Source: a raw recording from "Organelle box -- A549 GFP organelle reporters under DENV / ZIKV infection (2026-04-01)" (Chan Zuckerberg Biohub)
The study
Live human A549 lung adenocarcinoma cells, each well carrying one GFP-tagged organelle marker (SEC61B, TOMM20, EEA1 or CLTA), were imaged on a spinning-disk confocal every 6 h, either uninfected or infected with Dengue or Zika virus, in two replicate wells each.

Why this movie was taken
It is one of 17 EEA1 fields from the Dengue wells (C3, C4), here well C4; uninfected and Zika fields serve for comparison. It was not selected for what it shows and may be uneventful. Left: GFP-EEA1 (early endosomes), a maximum projection that may not span the whole cell depth, gamma 0.7, brightest parts can saturate. Right: label-free phase of the same field, one plane. Scale 0.352 µm per pixel. Only 4 frames, at 0, 6, 12 and 18 h after the first; filming began a few hours after virus was added, exact delay and dose not given. No channel reports which cells are infected. Cells can move, divide or detach unseen between frames. Bleaching, drift and focus are uncorrected; fields of one well may overlap and are not independent replicates.
Question the movie can be used to ask: do the number, brightness or distribution of EEA1 spots, or the shape, number and attachment of the cells, change over 18 h in a Dengue-exposed well, and does any change differ from uninfected wells?

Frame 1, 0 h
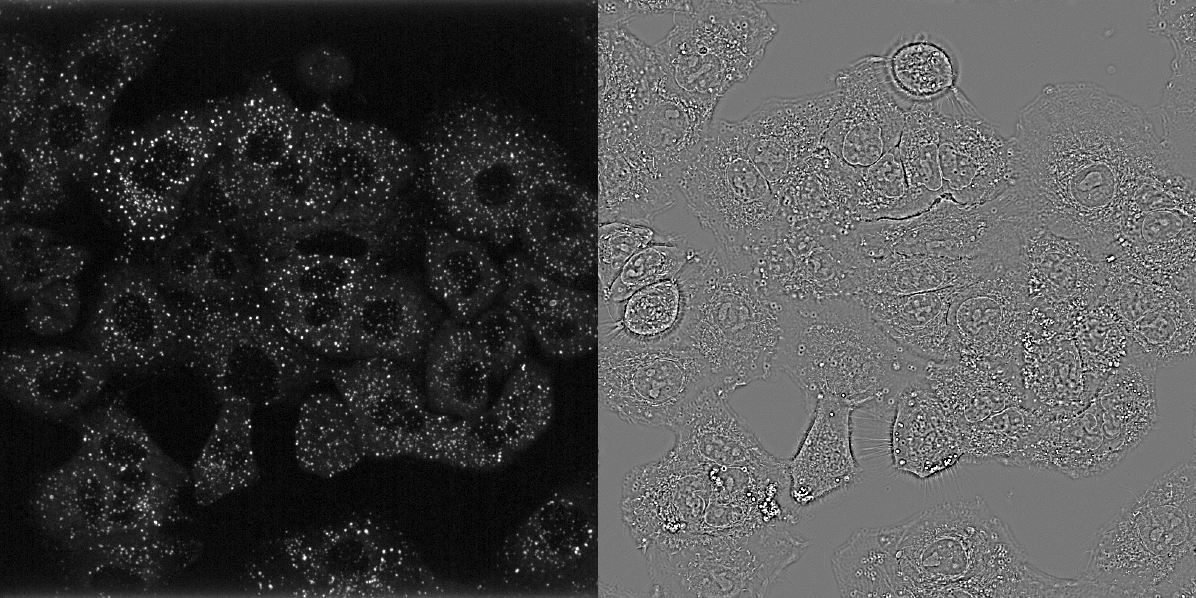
The A549 cells are growing as flat epithelial islands, and each sorts what it swallows through early endosomes, the compartments marked here by GFP-EEA1. EEA1 is recruited from the cytosol by active Rab5 and the lipid PI3P, and it tethers incoming vesicles so they fuse; cargo is then recycled or sent on toward lysosomes. In monkey kidney cells, Dengue passes through Rab5 endosomes and fuses mostly from late endosomes within about 17 minutes [PMC2592694]; it then replicates on ER membranes. Because filming began hours after virus was added, much of the first wave of entry has probably passed, so the movie mainly asks whether later infection disturbs endosomes or cell attachment.

At this point the endosomal system looks intact: most cells hold many separate puncta dispersed through the cytoplasm, over a faint haze that is probably unbound EEA1, with nuclei standing out as dark gaps. Cells differ already. At the upper edge of the main island, larger, brighter endosomes surround two neighbouring nuclei with a line between them, probably a pair of adjoining cells, which could reflect expression level or endosome fusion. Most cells are well spread with clear nuclei. A few are rounded, and some edges trail retraction fibres; these could be dividing, moving or loosening cells. Refractile granules already cluster on the lower-left cells. Nothing here identifies infected cells, so this is a baseline, not evidence of a viral effect.

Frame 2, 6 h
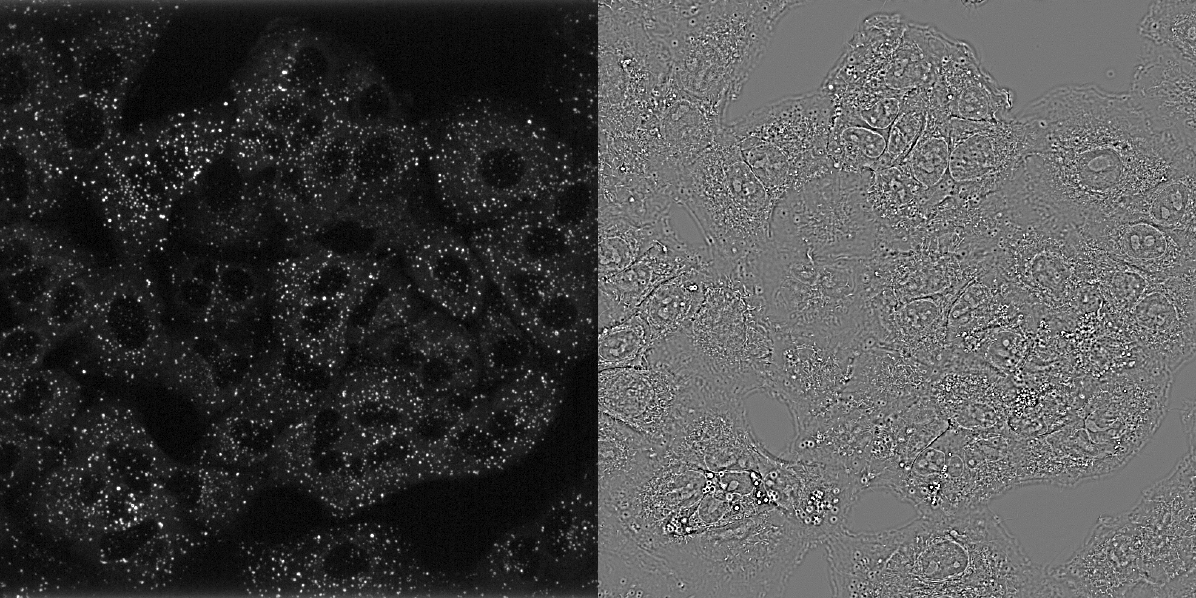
The cells are still spreading and adhering, with no sign of mass detachment; they now cover about 91% of the field, up from 84%. The rounded cell at the top of the main island is gone, and flattened cells with at least two nuclei now occupy that edge; it probably divided and its daughters respread, although neighbours could have moved in unseen. The rounded cell at the left has likewise given way to flat cells. Along the lower edge, the cells that trailed retraction fibres have been replaced by a broader, continuous margin, so those fibres probably reflected movement or shape change rather than the start of detachment.

Early endosomes remain separate, dispersed EEA1 puncta, implying that Rab5 and PI3P still recruit EEA1 to membranes. Dim and bright cells persist side by side, and the upper pair of cells keeps its large endosomes. A thin, apparently multinucleate cell at the centre-left already holds its few puncta mainly between its nuclei, probably where its microtubules converge. Refractile granules persist on the lower-left cells and are only slightly more extensive than before; a patch now also lies beside them. They may be vacuoles, lipid droplets or debris. None of this identifies infection, and uninfected A549 cells also divide and migrate.

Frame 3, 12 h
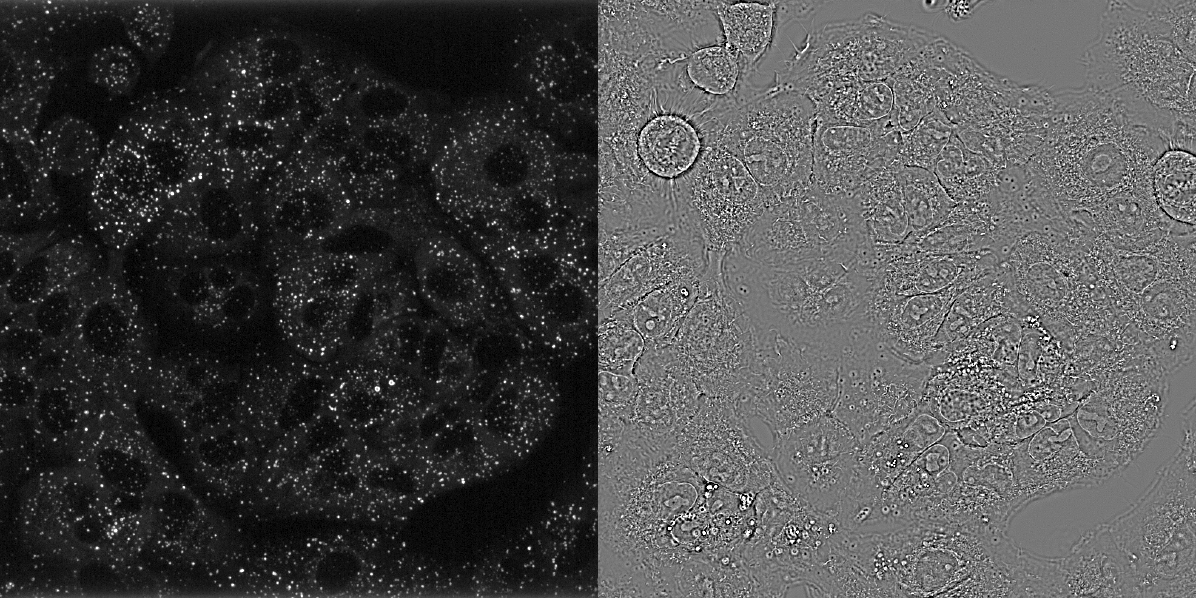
The population is still dividing and rearranging. At the upper left, where flat cells lay 6 h ago, one cell is now spherical and held by radiating retraction fibres. Its EEA1 puncta lie mostly toward the periphery, over a haze that dims only slightly at the centre, with no sharply bounded nuclear gap. This fits mitosis, when the nuclear envelope breaks down and cytosolic EEA1 can enter the former nuclear space, although projecting a thick, rounded cell can also mask a nucleus. A dying cell is less likely, since its outline is smooth and its endosomes remain discrete. Two compact neighbours above it may be recent daughters, though their division went unseen. Another rounded cell at the right edge is ambiguous. Elsewhere, spreading cells have largely closed the small gaps along the lower side of the island.

Some endosomes have swollen. In a cell of the lower-right island packed with refractile granules, two EEA1 rings about 2 µm across, with dimmer centres, lie beside the nucleus; at this size EEA1 can be seen coating the rim of a vacuole, which probably grew by endosome fusion. Rings this size also occur in uninfected wells. The granule-bearing lower-left cells hold a tight cluster of enlarged endosomes, and the upper pair keeps its large ones, a lasting trait. The multinucleate cell still gathers its puncta between its nuclei, probably by dynein-driven transport toward a shared microtubule-organising centre. There is no field-wide endosome collapse or cell loss, and nothing specific to Dengue.

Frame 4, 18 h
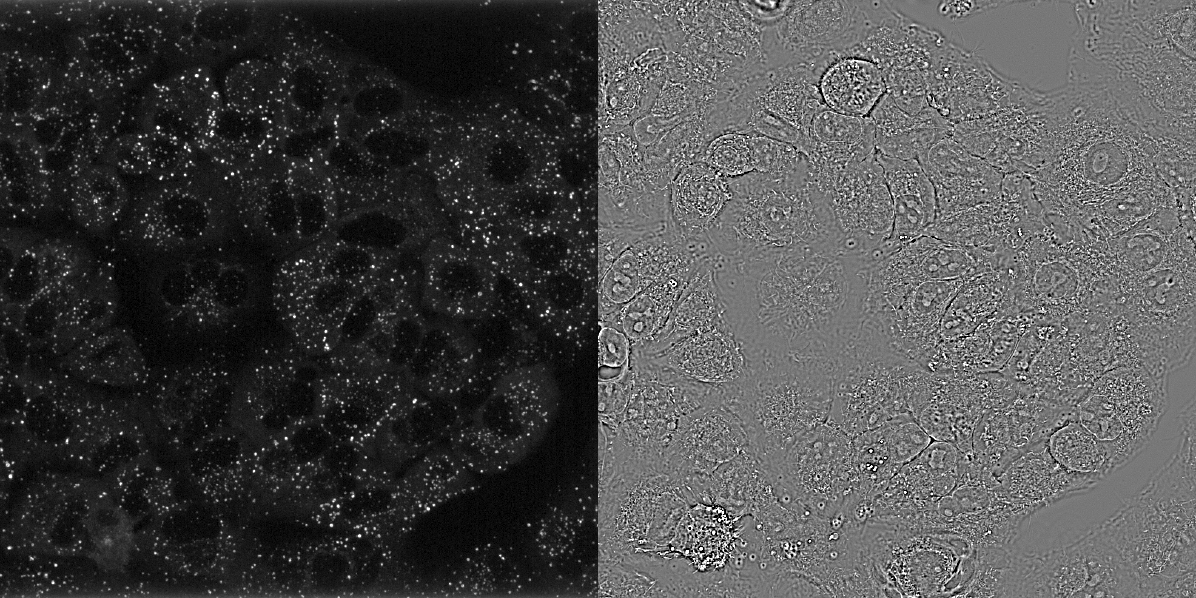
The island is still dividing and filling in, but one cell now looks to be dying. At the lower left, where refractile granules have sat since the start, a cell has contracted into a rough, granular mass. Its tight cluster of enlarged endosomes is gone: almost no EEA1 puncta remain and the haze is about half as bright again. Loss of Rab5 or PI3P from failing endosomes could release EEA1 this way, though a thicker, contracted cell and autofluorescence may contribute. Dengue could be the cause, but so could ordinary cell death, and comparable granular masses occur in uninfected wells.

The spherical upper-left cell is gone and flat cells fill the open space nearby, which is compatible with a completed division. Two compact cells now lie close to where the pair with large endosomes was, so they may descend from that pair, be the pair itself after contracting, or be daughters of the spherical cell. A new rounded cell in the upper island shows puncta in an even haze without a nuclear gap, so it is probably mitotic too. Large endosomes are now spread over several smaller neighbouring cells, so the trait may have been inherited through division.

The swollen ring endosomes in the lower-right island are gone, and the refractile granules there have thinned, so that cell's change was transient or the cell moved. The multinucleate cell keeps its puncta between its nuclei. There is no widespread endosome loss or detachment, so a Dengue effect is not shown here.

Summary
These A549 cells sort endocytosed cargo through early endosomes, where active Rab5 and PI3P recruit EEA1 to tether membranes for fusion. At 0 h most cells held dispersed EEA1 puncta over a faint, probably cytosolic haze. By 6 h the rounded cells had given way to flat ones and the lower edge, once trailing retraction fibres, had become a broad margin. At 12 h a spherical cell at the upper left was probably in mitosis; at 18 h another appeared in the upper island. The cells went from covering about 84% of the field to 96%, consistent with division, spreading and migration. Most cells kept discrete endosomes throughout, while the thin multinucleate cell gathered its puncta between its nuclei from 6 h on. At 12 h one granule-laden cell in the lower-right island held two ring-shaped endosomes about 2 µm across, gone by 18 h. The clearest decline was in one lower-left cell, which by 18 h was a rough, contracted mass with mostly diffuse signal, probably dying. Infection of any cell is unknown.

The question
The movie answers partly. EEA1 puncta stay numerous and dispersed, their typical brightness hardly changes, and there is no field-wide clustering or enlargement. Cells round and reflatten, crowding increases, and there is no mass detachment. Rounding, refractile granular masses and rings about 2 µm across also occur in uninfected fields, so none marks Dengue. One difference is suggestive: by automated count, puncta per cell-covered area fell about 15% here from 0 to 18 h and changed by −5% and +1% in two other Dengue fields, but rose 12–29% in three uninfected fields. The Dengue fields started more crowded and, apart from one near-equal start, richer in puncta, bleaching is uncorrected, and three fields from two wells per condition are not independent replicates. Crowding or well differences could explain it, so a Dengue effect is not established; subtle or later effects remain possible.

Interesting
1. Refractile granules lay on the lower-left cells from 0 h, and a tight cluster of bright endosomes sat among them until 12 h; both preceded the contraction at 18 h, when the puncta vanished. The granules could be vacuoles, lipid droplets, lysosomes or debris. The sequence is fairly clear, though cell identity and cause are uncertain. Frequent imaging with lipid, lysosome, caspase and Dengue NS3 markers would test this.

2. Large endosomes marked two adjoining upper-left cells (or one binucleate cell) from 0 to 12 h; at 18 h several smaller cells there carried them. The two compact cells lie close to the pair's former position, so they may be its descendants. Inheritance is plausible, with low to moderate confidence. Lineage tracking with EEA1 and Rab5 measurements would test it.

3. The multinucleate cell's endosomes gather between its nuclei from 6 to 18 h, perhaps around clustered centrosomes. The pattern is fairly clear; the mechanism is a guess. Centrosome and microtubule labelling, with dynein inhibition, would test it.

